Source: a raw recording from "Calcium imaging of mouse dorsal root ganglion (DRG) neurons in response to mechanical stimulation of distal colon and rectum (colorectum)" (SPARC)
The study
The authors image whole DRGs ex vivo, still connected to the distal colon and rectum, while the gut is distended, sheared by fluid flow or perfused with chemicals, to characterise colorectal sensory neurons and map where they lie. The collection covers many mice and spinal levels.

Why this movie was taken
It is one recording of many, not chosen for what it shows, and may be uneventful. It shows the L5 DRG of mouse 20200609 (female, 19.7 weeks, zymosan group). The stimulus, read from the file name, is fluid flow along the colorectal lining (mucosal shear); onset times are not recorded. VGLUT2 sensory neurons express GCaMP6f (brighter when calcium rises); widefield. Only a small share of a ganglion's neurons serve the colon. Top: fluorescence as deposited, reduced in size. Bottom: same field, aligned, each spot's rise over its baseline relative to its surroundings (black none, white 4%), lightly smoothed; it hides field-wide changes, and focus shifts, movement or debris can light it up. Rings or crescents there are probably dust. 175 frames, 0 to about 35 s (timing inferred from this mouse's other recordings); one frame in 12 kept, so brief events can be missed. Scale not recorded.

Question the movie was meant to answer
Do any neurons in this ganglion change calcium during the recording, and if so which, when and for how long?

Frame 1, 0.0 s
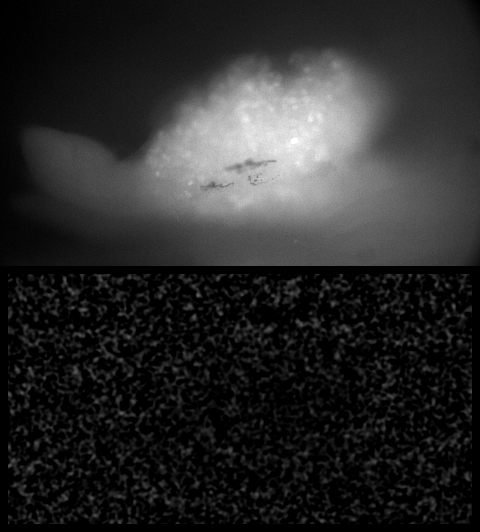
The ganglion is a cluster of sensory cell bodies sitting on the path between gut and spinal cord. Each neuron sends one axon branch to peripheral tissue and another centrally, and the soma lies off a T-junction. When shear opens mechanically gated channels in a colonic ending, directly or through signals from the lining, spikes travel inward; those invading the soma open voltage-gated calcium channels, and GCaMP6f brightens within a fraction of a second, then fades more slowly as calcium is cleared. The experiment asks which L5 somata do this when fluid runs along the mucosa. Very few are expected. In an earlier study of this kind of preparation, L6 held 90.8% of 791 colorectal afferents and L5 only seven, all of them stretch-sensitive neurons with high thresholds and none of the shear-sensitive classes [PMC6513768]. Zymosan, an inflammatory agent, may have sensitised those present.

At the start the ganglion appears quiet. Many round somata stand out from a diffuse glow of out-of-focus neurons and axons, and dimmer nerve or root tissue continues from both ends. One soma near the middle is especially bright, but steady brightness could mean high GCaMP6f expression, raised resting calcium or poor health as easily as firing. The change map shows only fine noise, with no soma-sized rise. The dark branching streaks on the surface are probably pigment cells or blood-filled vessels.

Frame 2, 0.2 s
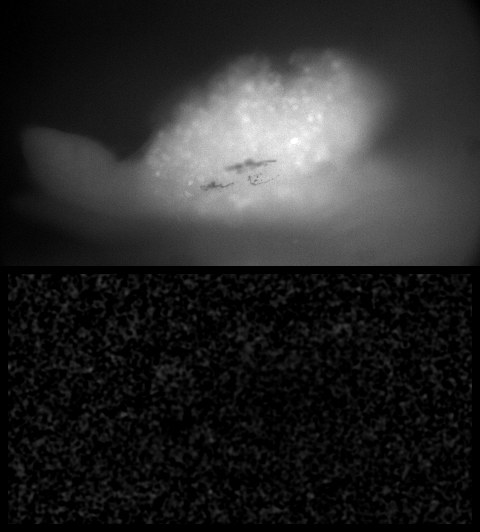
The ganglion stays quiet over this fifth of a second: no neuron shows a calcium rise that stands out from the noise. The same somata remain visible, including the very bright one near the middle, which gives no matching signal in the change map, so its brightness is still a steady state and not a new burst of spikes. A faint, diffuse patch over the somata at one flank of the ganglion is weak and lacks a cell outline, so it does not count as activity.

GCaMP6f usually begins to brighten within tens of milliseconds of a spike, so a strong burst reaching a soma early in this interval should already have begun to show. One or two spikes, or firing in a deep, blurred cell, could still be missed. Without a recorded onset time, this silence may simply mean that the flow has not begun.

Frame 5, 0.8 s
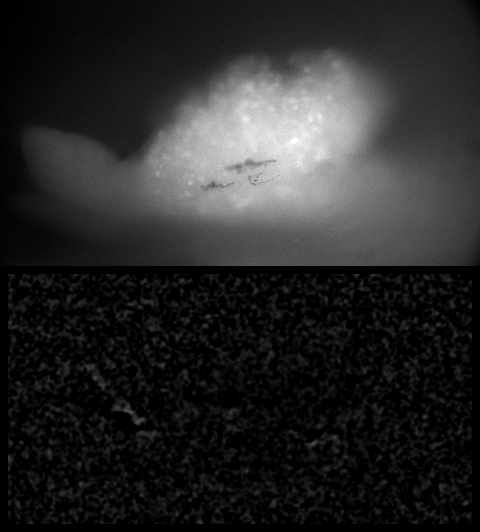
No neuron in the ganglion shows a convincing calcium response yet. The new signal is a faint, elongated band in the cleft between the ganglion and the paler lobe of nerve or root tissue beside it. It is barely detectable at 0.4 s, clear by 0.6 s and still present at 0.8 s. A shorter, weaker streak appears near the ganglion's lower margin by 0.8 s.

A firing sensory neuron should light up as a compact, soma-sized spot. These streaks instead seem to follow tissue borders, and the main one has a darker strip beside it, so the tissue is more likely shifting or tilting by a tiny amount. Fluid entering the attached gut could tug on the nerve and cause this, but so could drift in the bath, so it does not date the start of the flow. Calcium in an axon bundle is possible but less likely, because no somata brighten with it. The diffuse flank patch seen at 0.2 s has gone, which supports dismissing it.

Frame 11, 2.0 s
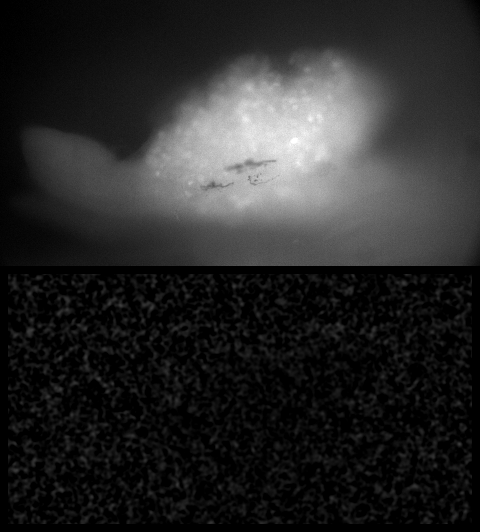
The ganglion's neurons remain quiet through 2.0 s, with no soma rising above its resting calcium by more than the noise. The band in the cleft beside the paler lobe weakens after 1.0 s, is barely visible at 1.2 s and is gone by 1.4 s. The fainter streak at the ganglion's lower margin fades over the same period.

This joint fading at two separate tissue borders fits a small shift or tilt of the ganglion that then relaxed. The decay alone does not settle it, because GCaMP6f in an axon bundle could also dim within several tenths of a second after a short burst. But no somata brightened during or after the band, so movement remains the better reading.

The very bright soma is still steady, with no rise in the change map. Either the flow has not started, or it is not driving visible L5 neurons strongly enough to detect.

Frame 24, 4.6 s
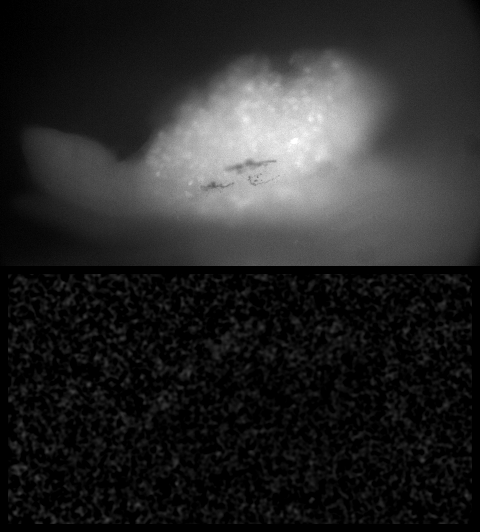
The L5 neurons stay at rest through 4.6 s, with no soma showing a calcium rise that lasts or clearly exceeds the noise. One small spot appears at 2.4 s and is gone by 2.8 s, but it lies in the cleft between the ganglion and the paler lobe, where the earlier band was and where no soma is visible. It is probably a small tissue shift or a passing particle. A single axon cannot be excluded, but nothing brightens in the ganglion with it.

By 4.6 s, faint diffuse patches lie over the flank facing that lobe. Similar haze has come and gone there before, and it outlines no cell, so slight movement or focus change explains it better than a group of neurons firing together.

The very bright soma remains steady. This extended quiet makes strong ongoing firing in visible neurons unlikely, but a brief, weak response could fall between the sampled frames, and the flow may not have begun.

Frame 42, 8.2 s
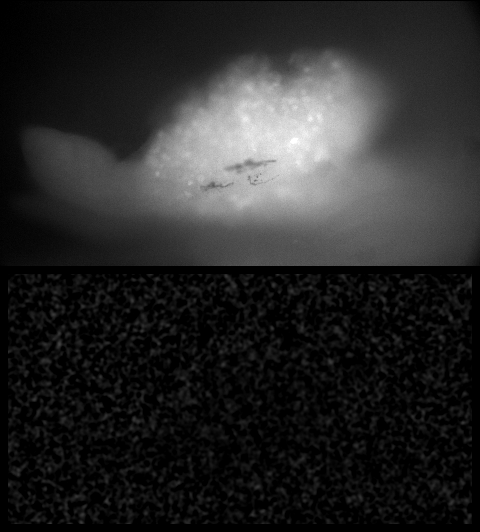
The L5 neurons remain at rest through 8.2 s, but the tissue that carries them is jolted. The ganglion creeps slowly until 7.6 s, then between 7.6 and 7.8 s jumps by a small fraction of a soma's width and starts to jitter. The start of flow tugging on the attached gut is a plausible cause. In four other stimulated recordings, three from this mouse and one from an L6 ganglion, the tissue likewise stays still for about five seconds before it begins to shift, although one L5 ganglion from another mouse recorded under shear shows no such start. A jolt is not a neural response: no soma brightens as a compact spot with it, and the very bright cell near the middle stays steady.

The localised change is again in the cleft beside the paler lobe, where a small spot appears at 5.8 s, is gone at 6.4 s and returns more faintly at 7.0 s. Its return to the same border makes the passing particle suggested earlier less likely. Small movements of the tissue edge explain it better, although brief calcium rises in an axon there cannot be ruled out. The haze along the ganglion's adjoining flank has faded by 8.2 s without outlining a cell.

A soma driven by sustained firing should hold its calcium up across several of these samples, and none does. Single spikes could still go undetected.

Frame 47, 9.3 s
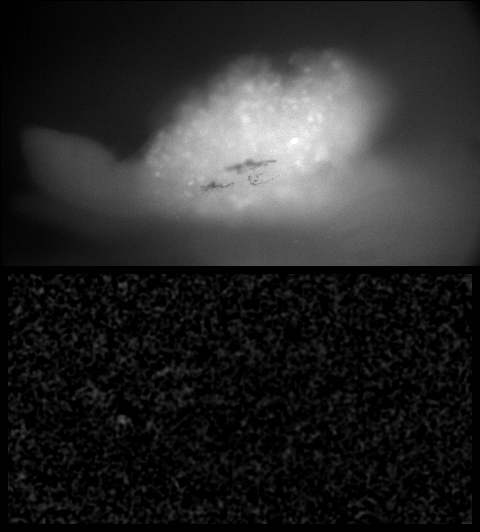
The L5 neurons stay at rest through 9.3 s: no soma brightens as a compact spot, and the very bright cell near the middle remains steady. The ganglion keeps jittering after the jolt at 7.8 s, and the paler lobe now shifts relative to it, changing position abruptly at about 8.6 s. The cleft between them changes at the same moment: a small spot there is absent at 8.4 s, present by 8.6 s and still visible at 9.3 s, so it has lasted longer than its previous appearances.

A GCaMP6f rise in an axon bundle could start that abruptly and persist under continued firing. But the spot sits where the two tissue edges meet, with a darker patch beside it, and faint haze appears with it along the lobe's upper margin and the ganglion's adjoining flank. Brightening at several borders just as the lobe shifts fits movement, this time held for over half a second instead of relaxing quickly. Flow tugging on the attached gut could cause that and would put its onset near 7.8 s, but bath or stage movement could do the same, so that date is only a guess.

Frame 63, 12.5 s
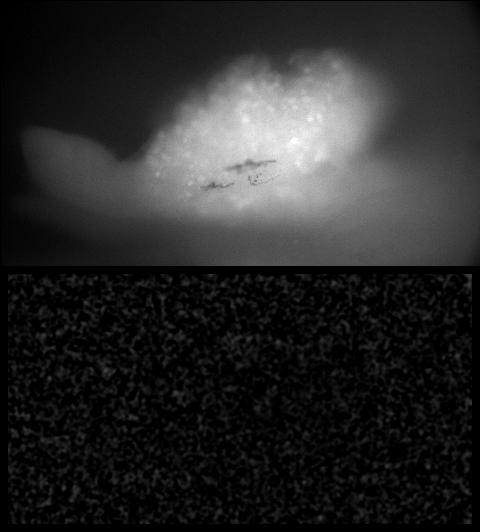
The L5 neurons remain at rest through 12.5 s: no soma brightens as a lasting, compact spot, and the very bright cell near the middle stays steady. The change beside the ganglion now looks more clearly mechanical. The spot in the cleft lengthens at 9.9 s, is strongest at 10.3 s with a second spot up the sloping margin of the paler lobe, fades by 11.5 s, returns along the same line at 11.9 s and is gone at 12.5 s.

Calcium in an axon bundle would be expected to follow the fibres, whereas this signal traces the lobe's outer edge down into the cleft. A tiny fleck below the ganglion, too small for a soma, also lights up in several of these frames, which fits tissue rocking slightly and relaxing. Pulsed flow or bath perfusion could drive that, but the sampling is too sparse to establish a rhythm, and nothing here shows a neural response to shear.

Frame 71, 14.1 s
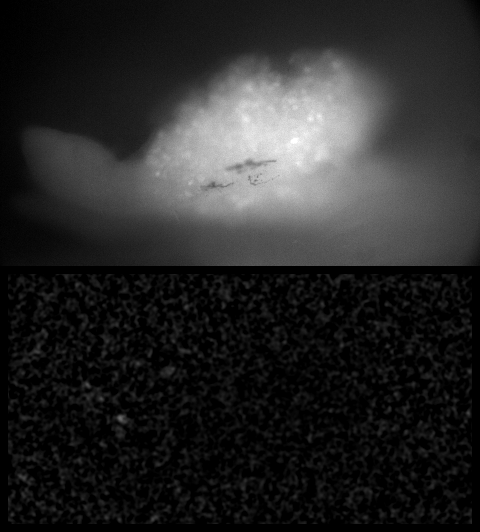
The L5 neurons still show no convincing calcium response by 14.1 s, and the very bright soma near the middle stays steady, but the tissue beside them seems to be shifting again. Change along the paler lobe's sloping margin is faint at 13.1 s, the cleft spot becomes clear by 13.5 s, and at 13.9 s a soft patch on the ganglion's facing upper edge joins them. At 14.1 s the margin signal has weakened, while the cleft spot and the edge patch remain.

The edge patch is about soma-sized, so it is the nearest thing yet to a candidate neuron. However, it is very faint, lies on the blurred outline of the ganglion where no distinct cell body can be seen, and appears along with change at the other borders. A slight tilt or shift is therefore more likely than firing. A lasting rise there after the borders settle would favour a neuron; fading along with them would favour movement.

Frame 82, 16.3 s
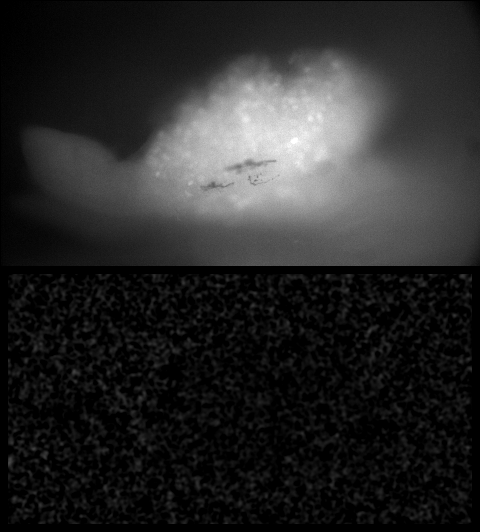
The L5 neurons remain at rest through 16.3 s, and the one candidate from the last note now looks like movement. The soft patch on the ganglion's upper edge is gone by 14.5 s, together with the cleft spot and the signal along the paler lobe's margin. Calcium in a soma that had been firing strongly would usually take longer to clear, and would have no reason to fall in step with the neighbouring tissue borders. A faint, brief transient could fade this fast, so the timing alone does not exclude a neuron.

The cleft spot returns weakly at 15.3 s, is clearer at 15.5 s, and has faded out by 16.3 s, while the small fleck below the ganglion lights up at 15.3 and 15.5 s. The edge patch does not return with them. This is probably another slight rocking of the tissue, smaller than the last. The very bright soma stays steady, so there is still no detectable response to shear, if flow has begun.

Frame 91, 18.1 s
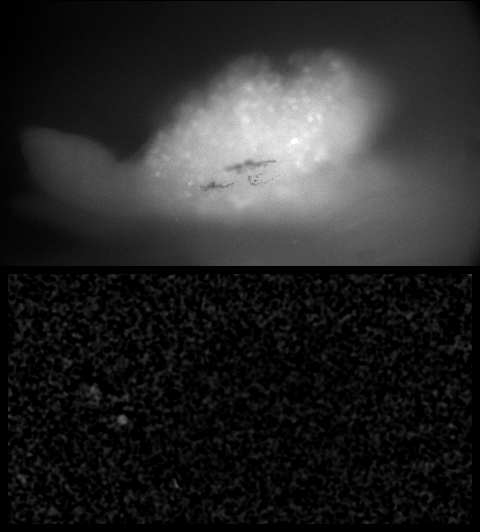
The L5 neurons remain at rest through 18.1 s: no soma brightens as a compact, lasting spot, and the very bright cell near the middle stays steady. The cleft beside the paler lobe now gives better evidence for movement. At 16.5 s a dark patch opens there with a faint rim above it, and it is gone by 16.9 s. A bright spot then appears close to the same place at 17.3 s, persists, and is most compact at 18.1 s, when a softer patch joins it on the lobe's sloping margin.

A calcium rise in an axon would brighten the site, but would not readily explain a local drop just before it. An edge rocking one way and then the other explains both. The small fleck below the ganglion lights up from 17.3 s along with the spot, which also fits a shared shift. This may be gut or bath motion reaching the tissue, but no neural response to shear is detectable.

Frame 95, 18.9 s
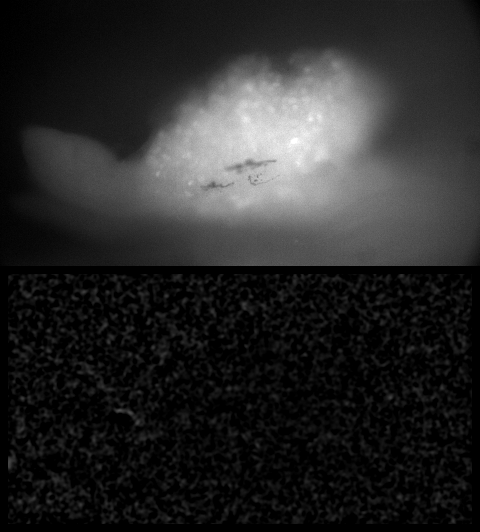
The L5 neurons show no detectable calcium response through 18.9 s: no soma lights up as a lasting, compact spot, and the very bright cell near the middle stays steady. The cleft beside the paler lobe repeats its earlier reversal in the opposite order. The bright spot holds until 18.3 s and is gone by 18.5 s, and by 18.7 s a dark patch with a thin curved rim has taken its place and persists. The soft patch on the lobe's margin is also gone by 18.5 s.

Clearing calcium would return an axon to baseline, but would not readily leave a local deficit edged by a crescent. A small shift explains this better, and the crescent suggests that the cleft signal may partly be a dust speck against which the tissue moves, rather than only the tissue edge rocking as I proposed earlier. The faint patch on the ganglion's upper edge at 18.3 to 18.5 s fades too quickly to count as a response.

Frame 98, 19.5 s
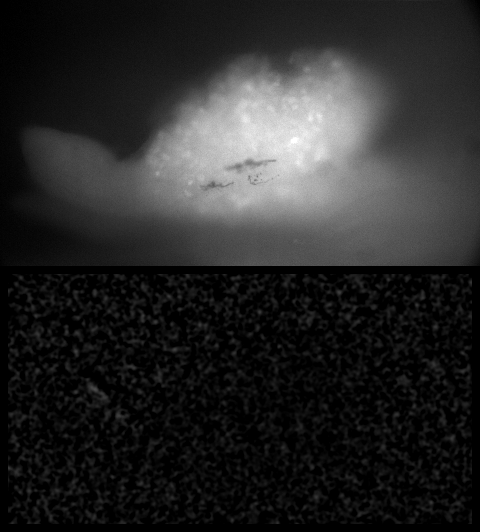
The L5 neurons remain at rest through 19.5 s: no soma brightens as a compact spot, and the very bright cell near the middle stays steady. The tissue beside them seems to swing back the other way. The dark patch and its curved rim in the cleft persist at 19.1 s, with the rim weakening, and are gone by 19.3 s. By 19.5 s a short streak lies along the paler lobe's sloping margin, with a faint spot below it in the cleft.

Passing from local deficit through baseline to brightening along an edge fits a small shift that reverses, and is hard to explain by calcium in axons. Since about 13.5 s, brightenings here have recurred roughly every two seconds, which could reflect pulsed perfusion or flow tugging on the preparation. However, the sparse sampling could make a faster vibration look this slow, so the rhythm neither identifies the source nor dates the onset of shear.

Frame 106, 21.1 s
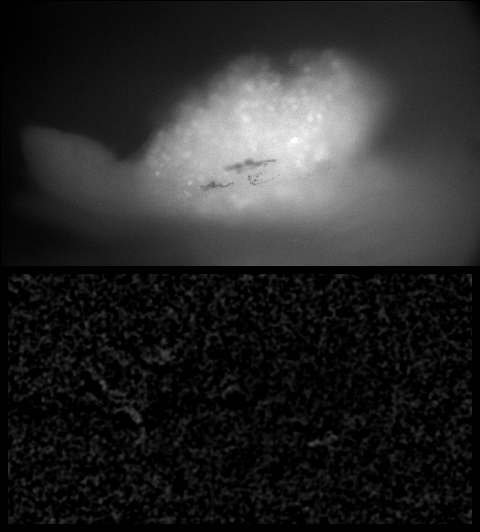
The L5 neurons still show no convincing calcium response through 21.1 s, and the very bright soma stays steady, while the tissue goes through another, wider shift. The streak on the paler lobe's margin and the cleft spot below it sharpen at 19.7 s and are gone by 20.1 s. A weak streak in the cleft at 20.5 s fades, then by 21.1 s a curved rim beside dark patches lies there, resembling the dark phases at 16.5 and 18.7 s.

This time the ganglion's upper edge also brightens, faintly at 20.9 s and more clearly at 21.1 s, and a thin streak returns at 21.1 s on the lower flank away from the lobe, beside a crease or shadow in the tissue. It lies where the short streak appeared at 0.8 s, when the cleft band was also strongest. Two returns to one site, each in step with a shift at distant borders, mark it as a fixed structure that lights up when the ganglion tilts, and its elongated shape does not suit a soma. Persistence after the borders settle would be needed to reopen the case for firing.

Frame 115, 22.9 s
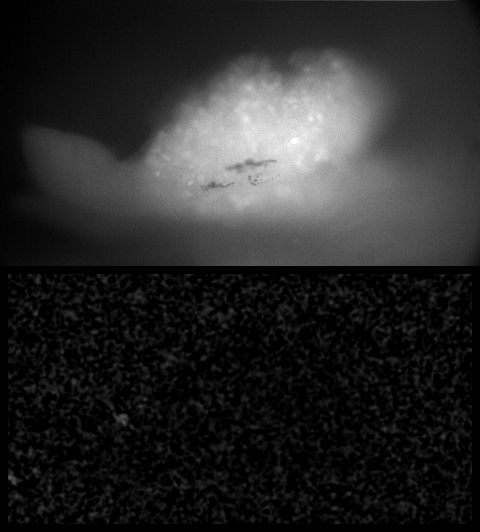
The L5 neurons remain at rest through 22.9 s, and the lower-flank patch raised last time as a possible soma now looks like movement. It is still there at 21.3 s, when the curved rim in the cleft and the line up the paler lobe's margin are strongest, but by 21.7 s it has gone along with the patch on the ganglion's upper edge, while the rim weakens. By 22.1 s the cleft is back to baseline too. A soma could clear a small calcium rise that fast, but it would have no reason to rise and fall with distant borders.

A spot then returns faintly in the cleft by 22.5 s and is compact at 22.9 s, about where the dark patch beside the rim had been. Deficit turning to excess at one site fits an edge or speck displaced one way and then the other. The very bright soma stays steady, so no response to shear is detectable.

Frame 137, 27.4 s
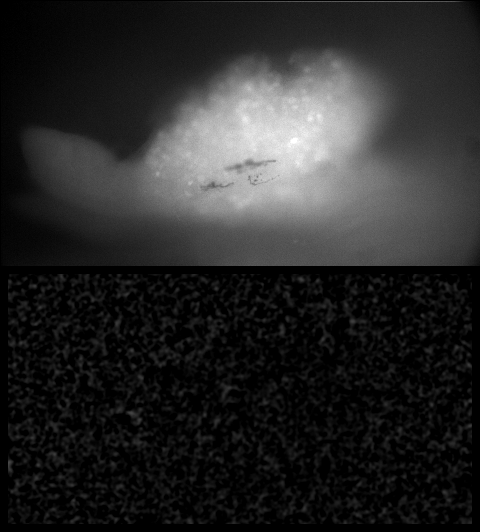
The L5 neurons remain at rest through 27.4 s: no soma brightens as a lasting, compact spot, and the very bright cell near the middle stays steady. The localised change is still in the cleft beside the paler lobe, and it reverses twice. The spot there dims at 23.5 s, recovers by 23.9 s, and is most compact at 25.1 s. By 25.5 s it has gone, and a curved rim above its place strengthens to 26.1 s. The spot returns weakly at 26.5 to 26.9 s, then by 27.4 s its place is darker than baseline and the rim is back.

Calcium in an axon could rise and clear at this pace, but would not leave a deficit under a rim, so a small displacement remains the better reading. The whole ganglion also keeps jittering from sample to sample about as much as it did near 21 s; only the wide change at distant borders has not recurred. If flow is running, it has not driven visible somata into strong, sustained firing; sparse spikes could still be missed.

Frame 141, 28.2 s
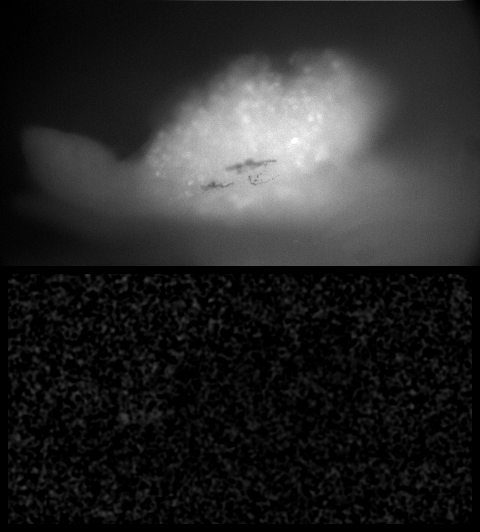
The L5 neurons remain at rest through 28.2 s: no soma brightens as a compact, lasting spot, and the very bright cell near the middle stays steady. The tissue beside them makes one more reversal. The rim over a dark patch in the cleft is clearest at 27.6 s and weakens by 27.8 s, and at 28.0 and 28.2 s a faint spot lies about where the dark patch had been.

The deficit at this site is about 1.6% and the following rise under 1%, so the swing is weaker than the one near 21 s, with only diffuse haze on the ganglion's adjoining flank. That does not mean the preparation has come to rest: the ganglion still jumps between samples about as far as before. Whatever moves it is still acting, and no neural response to shear is detectable.

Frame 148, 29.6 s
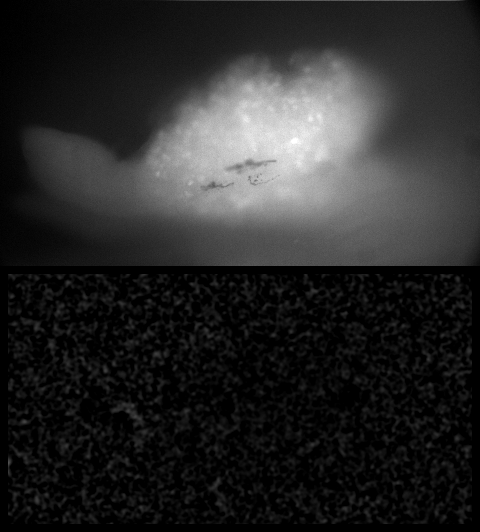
The L5 neurons remain at rest through 29.6 s: no soma brightens as a compact, lasting spot, and the very bright cell near the middle stays steady. The tissue beside them seems to swing back again. The faint spot in the cleft holds to 28.4 s, fades by 28.6 s and gives way to a deficit by 29.0 s, when a trace of the curved rim appears. The deficit then deepens and by 29.6 s the rim arches clearly over a dark patch near where the spot had been.

A short, weak streak at the ganglion's lower margin appears with it at 29.4 and 29.6 s, so a second border is again changing in step. Falling calcium in an axon could end the spot, but would not readily replace it with a deficit under a crescent, so a small displacement still fits best. The ganglion's jitter continues at the strength it has had through the middle of the recording. Its source stays unknown, and no neural response to shear is detectable.

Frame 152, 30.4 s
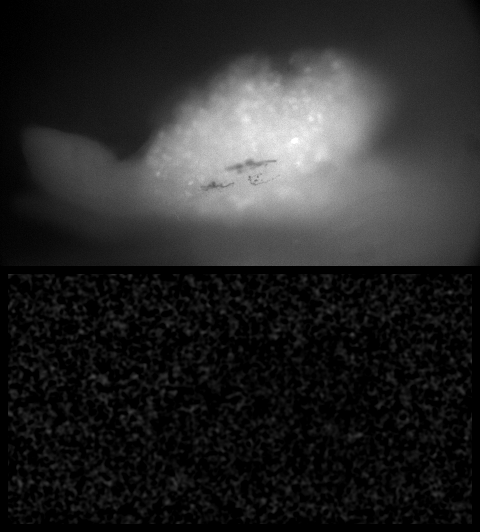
The L5 neurons remain at rest through 30.4 s: no soma brightens as a compact, lasting spot, and the very bright cell near the middle stays steady. The tissue beside them completes another small excursion. The curved rim over its dark patch in the cleft holds at 29.8 s, weakens at 30.0 s and is gone by 30.2 s, while the streak at the ganglion's lower margin has already faded by 29.8 s. The cleft then returns to about baseline by 30.4 s, so the swing is not a full reversal, at least not yet.

The thin fleck below the ganglion lights up again at 30.0 and 30.2 s, at the same place as in the earlier shifts at 9.9, 15.5 and 17.3 s. It is much too narrow for a soma, and its return to one spot points to something fixed, on the tissue or the optics, instead of a drifting particle. It brightens as the cleft rim fades, which fits a shared displacement. With no cell body brightening alongside it, it gives no evidence of a response to shear.

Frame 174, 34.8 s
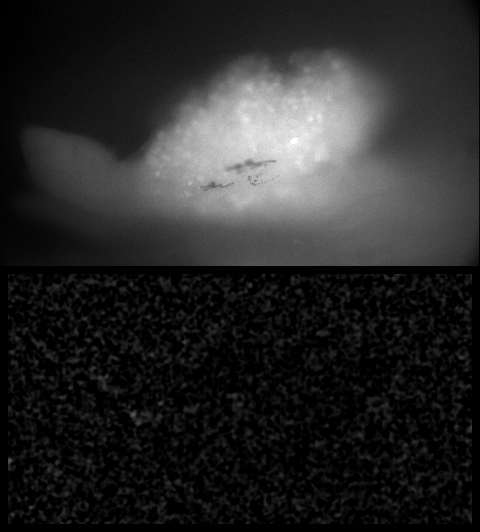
The L5 neurons show no calcium response through 34.8 s, and the tissue that carries them comes to rest. The ganglion's last large jump is at 31.6 s; after that it moves about a quarter as much from sample to sample. If flow caused the movement, it probably ended then. This mouse's other L5 shear recording also settles at 31.6 s.

The cleft now stops alternating: from about 32 s a dark patch under a curved rim stays in place, with a streak on the lobe's margin, and shrinks to a remnant of the rim by 34.8 s, as if the tissue has settled slightly away from its average position.

A faint patch inside the ganglion's flank facing the lobe, near 0.5% at 32.6 s and weaker by 34.0 s, might pass for a soma. It lies on the lower rim of a round dark patch that dims as it brightens, and a distension recording of the same ganglion shows a ring at the same place, so it is probably the edge of a dust shadow. A briefer, elongated spot at 33.2 s, deeper in the ganglion, also reaches only about 0.5% and matches no distinct soma.

The very bright soma stays steady. No visible soma rises by even 1% up to now; sparse spikes and deep cells remain possible.

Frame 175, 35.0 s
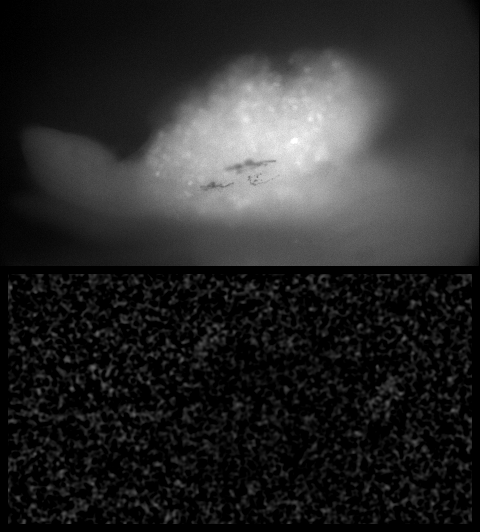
The L5 neurons are still at rest in the last frame: no soma lights up as a compact spot, and the very bright cell near the middle stays steady. The dark patch and the remnant of the rim in the cleft persist at 35.0 s, although stronger noise makes them harder to see, so the tissue is still holding its settled position. Faint, diffuse patches now lie on the ganglion's upper edge and on its far flank, away from the paler lobe. Neither outlines a cell, both sit on the blurred margin, and both barely exceed the noise in this frame. If they are real, a slight tilt or focus change explains paired changes at opposite edges better than two groups of neurons firing together. With no later frame, their persistence cannot be tested.

The recording therefore ends without a convincing calcium response to shear, though weak firing or a response in deep cells remains possible.

